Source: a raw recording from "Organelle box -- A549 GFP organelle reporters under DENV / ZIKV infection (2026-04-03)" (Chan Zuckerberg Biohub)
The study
Live A549 human lung adenocarcinoma cells, each well carrying one GFP-tagged organelle marker, were imaged in 3D every 6 h on a spinning-disk confocal with dengue virus, with Zika virus, or uninfected (two replicate wells).

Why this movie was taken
It is one of 9 fields from the dengue well (C2) filmed with the NCLN marker, part of a systematic collection for comparing organelles across conditions; it was not chosen for what it shows. Left panel: GFP-tagged NCLN, a marker for endoplasmic reticulum, as a maximum projection that may not span the full cell depth (gamma 0.7; brightest parts can saturate). Right panel: the same field in label-free phase reconstructed from brightfield, one plane. Scale 0.352 µm per pixel. Four frames, at 0, 6, 12 and 18 h after the first; filming began a few hours after virus was added, dose not given. No channel reports which cells are infected, and the machine-predicted nucleus and membrane channels are not shown. Cells can move, divide or detach unseen between frames; bleaching, drift and focus are uncorrected. Fields of one well may overlap and are not independent replicates.

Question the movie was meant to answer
In a dengue-exposed well, do the distribution or brightness of the ER marker, or the shape and number of cells, change over 18 h, and does any change differ from Zika-exposed and uninfected wells?

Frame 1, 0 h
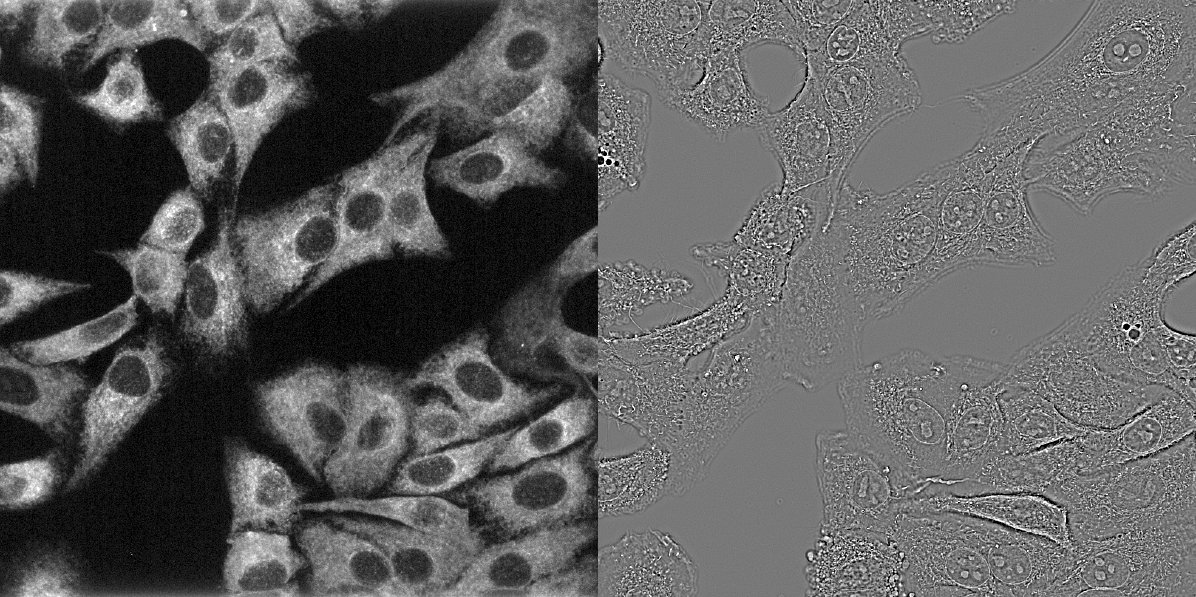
These A549 lung epithelial cells carry GFP on nicalin (NCLN), a membrane protein of the ER. From other work, nicalin belongs, with TMEM147 and NOMO, to a complex that joins the ribosome-bound translocon and helps insert proteins that cross the membrane many times. Dengue depends on this same organelle: its genome is translated at the ER into one polyprotein threaded repeatedly through the membrane, and in other studies its replication compartments form as invaginations of ER membrane, with new virions budding into the lumen. The experiment asks whether that takeover visibly redistributes or dims the marker, or costs cells.

At this first time point, a few hours after exposure, the ER looks ordinary. NCLN fills the cytoplasm as a fine meshwork, outlines several nuclei where the ER continues into the nuclear envelope, and thins toward the edges, while nuclei stay dark. The cells form subconfluent islands, mostly flat and adherent, with clear nucleoli and thin lamellae reaching into open space. A few compact or narrow cells look brighter, probably because they are thicker, though expression may also differ. A couple hold phase-dense vesicles, which are not specific to infection. Infected cells cannot be identified, and early infection could look just like this.

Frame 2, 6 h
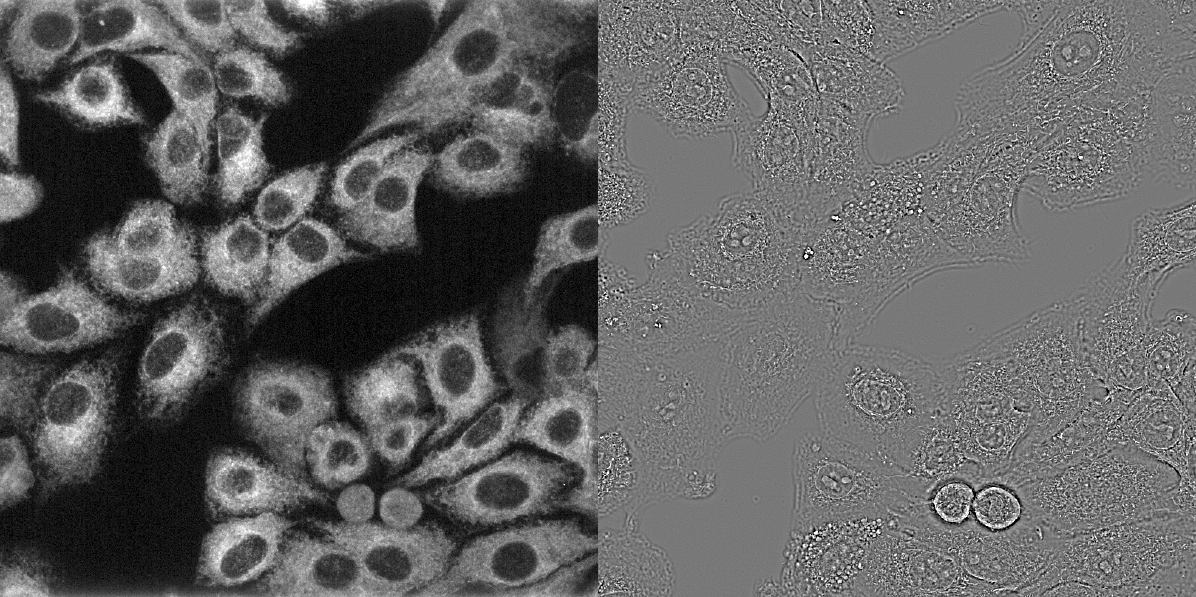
The cells keep moving, spreading and probably dividing, with no clear loss of cells six hours further into dengue exposure. Two smooth, equal-sized round cells now touch in the lower island, most likely sisters late in division. They sit where a narrow cell lay before, so they may be its daughters, though six-hour gaps leave this unproven. NCLN fills them evenly without a clear dark nucleus, as expected if dividing cells have reorganized their ER or if the projection misses part of their height. Rounding before death is less likely.

In many spread cells NCLN is stronger around the nucleus, with sharper envelopes and a lacy edge. Viral remodelling could contribute, but so could spreading or a focal shift. Two nuclei sharing one ER mass are probably overlapping neighbours; a binucleate cell is possible. In one cell, several round NCLN-poor areas beside the nucleus could be vacuoles or nuclear lobes. None of these changes is specific to dengue.

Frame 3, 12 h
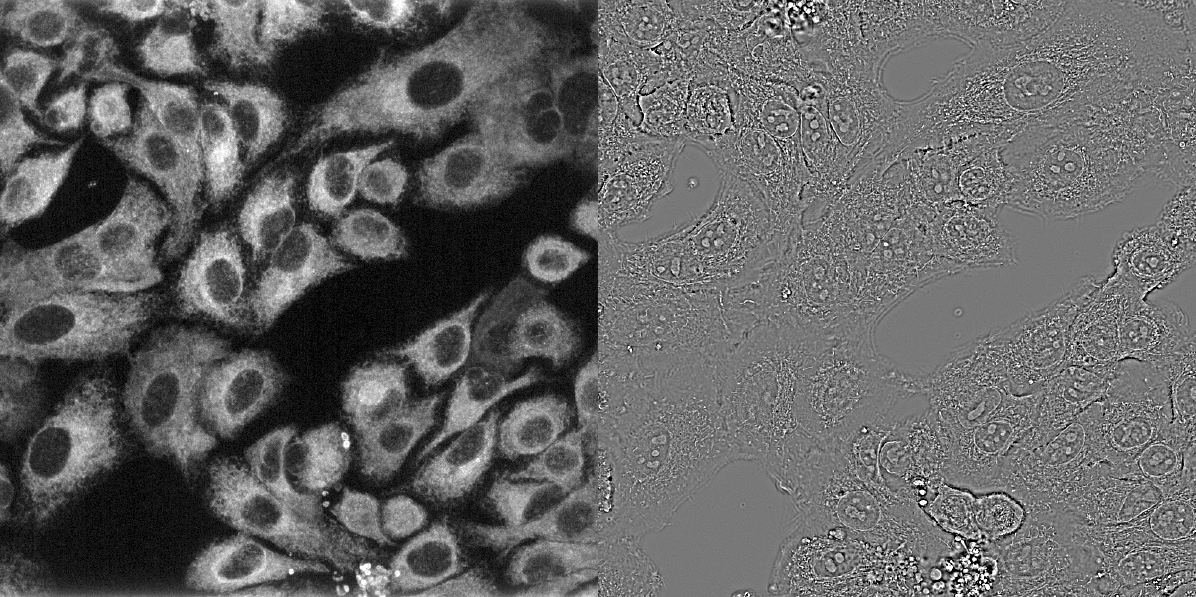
The population is still spreading and rearranging, but cells have probably begun to die. NCLN-bright round bodies now lie over a cluster of phase-dense vesicles at the lower edge of the field, with smaller fragments nearby, as expected if a dying cell broke into ER-containing pieces. Two cells with touching nuclei lay beside this spot at 6 h and only one such nucleus is clear now, so the other may be the cell that broke up, unless it moved out of view. A second vesicle cluster at the top of the field also carries NCLN in small round beads, fainter than the first. Autofluorescent debris is possible in both, and isolated deaths also occur in uninfected cultures, so this cannot be pinned on dengue.

Most cells look healthy, with flat bodies, clear nucleoli and NCLN still continuous from nuclear envelope to lacy edge, and together they cover more of the field than at 6 h (about 74% against 68%). The lower island is more crowded, probably through division and migration. There, two compact cells occupy the earlier round pair's position and have gained broader, less regular contacts. This fits sisters re-attaching, although A549 daughters usually spread faster, so stress or a newer division remains possible. In the upper-left island two compact, NCLN-bright cells now lie where one bright cell lay at 6 h, possibly another division. The ER shows no shared collapse or dimming that would point to viral takeover.

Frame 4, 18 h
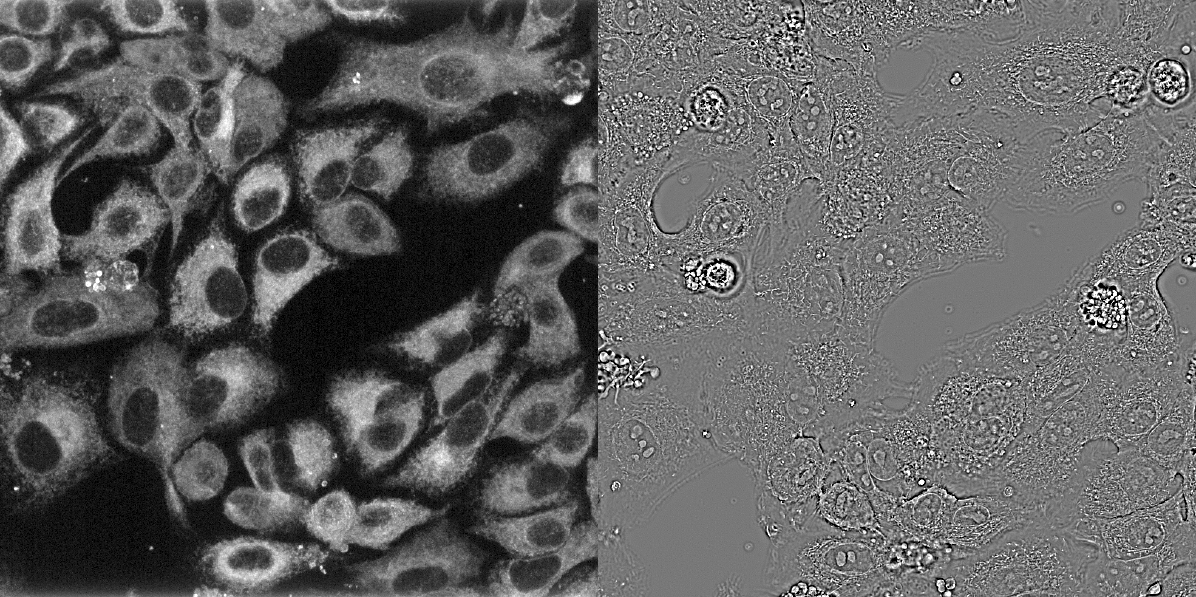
Cell death is now more evident, although most of the layer survives. Several round, vesicle-packed bodies have appeared on or among the flat cells, and some sit where a cell has gone missing, which favours local death over debris drifting in. A weakly NCLN-expressing cell in the lower island is no longer recognizable, and a body with faint NCLN beads lies in its place. In the upper-left island, a body with no clear NCLN lies where a compact, NCLN-bright cell was at 12 h; if that cell died, its body has lost the marker or lies outside the projected depth. At the outer edge of the upper island, the cell with the lobed NCLN-poor areas and its large-nucleus neighbour are gone, and two bodies lie close by, though either cell could have moved out of view. In other bodies NCLN forms bright beads and shells, suggesting fragmented, compacted ER, though autofluorescence could add to this. Dengue could contribute, but this field alone cannot separate it from ordinary culture loss.

Most surviving cells keep a dark, intact nucleus and continuous ER. In several, NCLN forms a denser patch on one side of the nucleus. Flaviviruses, dengue included, gather ER into perinuclear replication compartments in other cells (PMC10754076), but similar patches were already present here at 6 and 12 h, so they are not a new response, and cell shape or thickness could produce them. The compact pair has probably survived: one of two adjoining cells in its place has elongated and spread while the other stays compact. This favours slow re-attachment after division over death, if they are the same cells.

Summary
NCLN marks the ER membrane where multi-pass proteins are inserted, and other work shows that dengue translates its polyprotein and replicates its genome on this same organelle. At 0 h, a few hours after exposure, the A549 cells formed subconfluent islands with a fine ER meshwork continuous with the nuclear envelope. By 6 h many cells had a sharper perinuclear ER and a lacy edge, and two touching round cells were probably sisters finishing division. By 12 h the islands had rearranged and the lower one was more crowded, while two clusters of phase-dense vesicles carrying NCLN beads suggested the first deaths. By 18 h several vesicle-packed bodies lay on or among living cells, some where a cell had disappeared. Most cells remained attached, with intact dark nuclei and continuous ER, and one-sided ER patches persisted in some. NCLN-positive cells covered about 61, 68, 74 and 71% of the field at the four times, so spreading and growth levelled off as deaths became evident, and no shared ER collapse appeared.

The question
The movie answers this partly. NCLN distribution changed modestly: the ratio of signal beside the nucleus to signal 6–10 µm away rose from a median of about 1.3 to 1.6 by 6 h and stayed near 1.5. Another field of the same well did not show that rise, so it is not a well-wide response. Mean brightness of cell-covered area fell about 11% over 18 h, within the 10–20% fall in three uninfected fields, so bleaching or culture age could explain it. One-sided ER patches also occur in uninfected fields. The clearest difference is death: at 18 h, large vesicle-packed bodies were present in this field, in a second dengue field and in a Zika field, and absent from three uninfected fields, which had only small debris. Covered area also kept rising from 12 to 18 h in all three uninfected fields, but fell slightly in both dengue fields and rose only slightly in the Zika one. This fits a virus effect shared by dengue and Zika, but it rests on one well per virus, few fields and different starting densities, and no channel identifies infected cells. Migration across the field edges prevents a reliable net count.

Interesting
1. A cell in the upper island has several round NCLN-poor areas at 6 h and two touching ones at 12 h. Their NCLN rims, without a vacuole outline in phase, favour nuclear lobes or extra nuclei over vacuoles. By 18 h the cell is gone and two vesicle-packed bodies lie within about 20 µm, so it may have died. Confidence is low to moderate: lobed nuclei also occur in uninfected fields, and the cell could have left. A DNA and lamin stain with frequent full-depth imaging would decide.

2. One-sided ER patches, some beside an indented or off-centre nucleus, are present from 6 h onward. They could be viral replication zones, but similar patches in uninfected fields make polarity, crowding or thickness at least as likely. I am confident of the asymmetry but not of its cause. Staining for double-stranded RNA and dengue NS3 in the same cells, with blinded scoring of uninfected wells, would test it.

3. Vesicle-packed bodies at 18 h differ in NCLN signal. One with faint beads replaced a cell that was already dim, so living expression may explain part of this; another with no clear NCLN lies where a bright cell was, which fits marker loss or a position outside the projected depth. Some overlie healthy cells, and engulfment is a guess. Minute-scale imaging with a caspase reporter, a pH-sensitive dye and an untagged control would separate death, uptake, drift and autofluorescence.

